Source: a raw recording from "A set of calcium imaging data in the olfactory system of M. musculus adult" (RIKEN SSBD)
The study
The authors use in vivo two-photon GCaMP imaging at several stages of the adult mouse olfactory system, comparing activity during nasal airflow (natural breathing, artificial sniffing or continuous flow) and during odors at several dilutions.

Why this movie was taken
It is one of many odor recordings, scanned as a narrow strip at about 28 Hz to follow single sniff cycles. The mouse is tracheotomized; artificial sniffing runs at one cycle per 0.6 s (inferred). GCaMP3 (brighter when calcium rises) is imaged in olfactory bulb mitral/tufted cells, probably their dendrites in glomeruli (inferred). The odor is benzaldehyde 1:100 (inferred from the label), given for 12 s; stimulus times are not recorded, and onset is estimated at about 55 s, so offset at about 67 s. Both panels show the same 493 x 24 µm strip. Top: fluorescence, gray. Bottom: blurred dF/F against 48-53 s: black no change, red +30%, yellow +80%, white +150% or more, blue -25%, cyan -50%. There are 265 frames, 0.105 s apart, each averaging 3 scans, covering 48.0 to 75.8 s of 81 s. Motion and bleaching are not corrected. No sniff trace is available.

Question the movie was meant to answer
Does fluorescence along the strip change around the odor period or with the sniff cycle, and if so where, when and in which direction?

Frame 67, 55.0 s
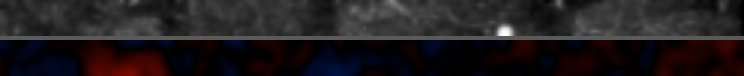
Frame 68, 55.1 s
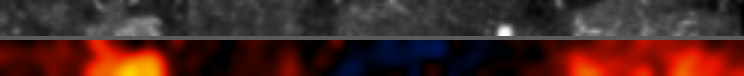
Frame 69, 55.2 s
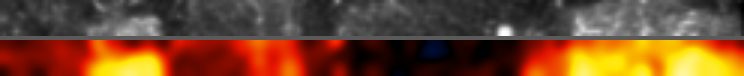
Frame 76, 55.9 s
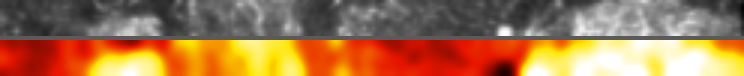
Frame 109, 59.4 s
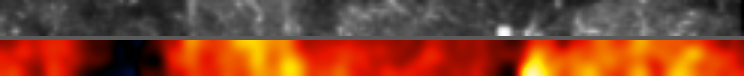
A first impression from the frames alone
The first patch to respond falls silent within about 3 s of continuing odor and stops following sniffs. Seen: this patch leads at 55.0 s, reaches about 120% at 55.5 s, halves by 57.0 s and is near rest by 58-59 s, while its immediate neighbours on both sides keep pulsing. The fall is smooth, without sniff peaks, and the resting rhythm is mostly gone for the rest of the movie. Odor is therefore still reaching the nose while this patch is silent. Inference: earliest onset together with fastest loss fits sensitive receptor neurons driven into depolarization block or strong adaptation at this high concentration. Feedforward inhibition arriving after the first sniffs is the alternative. Either would make the glomerulus an onset signal, possibly only at high concentration.

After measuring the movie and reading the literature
First glomerulus to respond quits while odor continues
In four of four recordings of one mouse field, the patch of smell-circuit tissue that reacts first to a strong benzaldehyde odor flares for two to three seconds and then returns to about its resting level, while neighbouring patches keep pulsing with every artificial sniff.

What cannot be tested comes first. These movies hold one odor strength, one field and no receptor terminals, so the proposed cause, receptor overdrive, is neither supported nor refuted. The tests it needs are weaker dilutions, terminal imaging, a second pulse and local GABA block.

What is seen is clear. In 4 of 4 trials, one patch of mitral/tufted neuropil brightens before its neighbours by 0.12-0.19 s, and before the strong right-hand region by less than a frame. It peaks within about a second, is half gone by 56.9-57.5 s and reaches 10% of its peak by 57.7-58.5 s. The neighbours act as built-in controls: they follow the 1.67-Hz sniffs until about 67 s, so odor and air still reach the nose. The patch's fall carries no strong sniff rhythm in any trial, although half the neighbour's rhythm would have been detected. The small rhythm left during odor is close to the neighbour's phase and weaker than in the strip above the patch in 4 of 4 trials, so it is mostly scattered light.

Several measurements narrow the claim. Two of four trials are still at +26% and +37% at 58-59 s. The patch lies below baseline during odor in 3 of 4 trials, not in trial 15; after odor in 4 of 4, partly through dimming in trial 11. The resting rhythm is mostly lost afterwards in 4 of 4, but the central region loses it too in 4 of 4, so this is no special property of the patch. Trial 14 cannot exclude a surviving resting rhythm during odor. The right-hand region is nearly as early and as large, yet keeps pulsing.

The processing is unlikely to have made the effect. Averaging three scans keeps 95% of the sniff rhythm, no patch pixels are clipped, the separately scaled panel agrees, and moving the region does not remove the silence. The excerpt hides recovery, inferred from the next trial's baseline.

The likeliest account is rapid loss of receptor input to a strongly driven glomerulus (about 60%). The nearest paper opened, PMC8059884, reports locked glutamate input becoming highly adapting at higher concentration and suppression usually matched by reduced glutamate. Delayed inhibition is a close rival (about 32%), since bulb output can adapt while input stays relatively stable. Depolarization block is only a guess.

The kind of response is known. What remains new is modest: near-complete return to rest within a 12-s odor, in one glomerulus, repeated 4 of 4 times. The source paper was not found and may plot it.

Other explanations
1. Delayed inhibition in the bulb silences cells that still receive input (about 32%). For: post-odor undershoot in 4 of 4; bulb output can adapt while input stays relatively stable; high-affinity glomeruli are predicted to be most reduced at high concentration. Against: the undershoot outlasts odor by at least 8 s; suppression usually comes with less glutamate.

2. Depolarization block of the mitral/tufted cells themselves (about 5%). Against: block would be expected to leave dendritic calcium raised (inference), and the signal returns to or below baseline.

3. Focus, drift, bleaching, averaging or display artefact (about 3%). Drift of about 2 displayed px (1.3 um) and texture change are real. Against: same timing in 4 of 4, with neighbours different; shifting the region by 6 px leaves the patch between -33% and +8% during odor; no zero or saturated patch pixels.

4. Odor depletion or airflow loss: rejected, neighbours lock until about 67 s.

5. Indicator saturation: might blunt sniff peaks at the top, but cannot explain the fall; Right pulses strongly from an even larger response in 3 of 4 trials.

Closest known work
Nearest opened: PMC8059884. Same: glutamate and calcium imaging on mitral/tufted dendrites with 2-Hz inhalation; locked responses become "highly adapting" at higher concentration in many glomeruli, strongest responders adapt more in awake mice, biphasic responses occur, inhalation coupling is lost. Differs: 2-4 s odor; no return to rest within a 12-s odor in the passages read. Left as new: only this completeness over 12 s in one glomerulus.

PMC8474650 (opened): mitral/tufted output adapts over repeated pulses while receptor terminals stay relatively stable. Differs: repeated pulses, not one long odor.

PMC11908152 (opened): mitral/tufted glomeruli, benzaldehyde included, with responses shrinking at high concentration, linked to sensitivity and modelled by inhibition. Differs: authors say it is not rapid adaptation.

PMC5890244 (opened): strongest ligand gives an early excitatory transient in sister mitral/tufted cells. Differs: spikes, first sniff.

PMC8578712 (opened): glutamate-receptor block reduces slow adaptation of glutamate drive. Differs: pharmacology, no such silencing case read.

PMC4672005 (opened): mitral/tufted adaptation and concentration coding. Differs: unit spikes.

PMC4585128 (abstract only): habituation after 30-s odor. Differs: tests later responses.

PMC6666444, Lecoq 2009, "Peripheral adaptation codes for high odor concentration in glomeruli" (unavailable; title from reference lists): probably the closest precedent, unread.

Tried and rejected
- Residual locking in the silent patch looked like persistence; phase close to N1, smooth fall-off and smaller size than in the strip above point to spill-over.
- Selective loss of the airflow rhythm: withdrawn, Central loses it too.
- Undershoot during odor in all trials: withdrawn, 3 of 4 and weak in one of those.
- Injection test for the patch's own rhythm during odor: passes in 3 of 4, inconclusive in 14.
- Drift or focus: shift estimates and shifted regions do not explain the transient.
- Averaging: the 3-scan mean passes 95% of a 1.667-Hz rhythm, so it could not erase sniff peaks.
- Display scaling: bottom panel decoded separately gives the same time course; no patch pixels clipped.
- Excerpting: only 48-75.8 s is shown, so recovery is seen only as the next trial's baseline.
- An unlisted file was refused; the first script failed on an import.

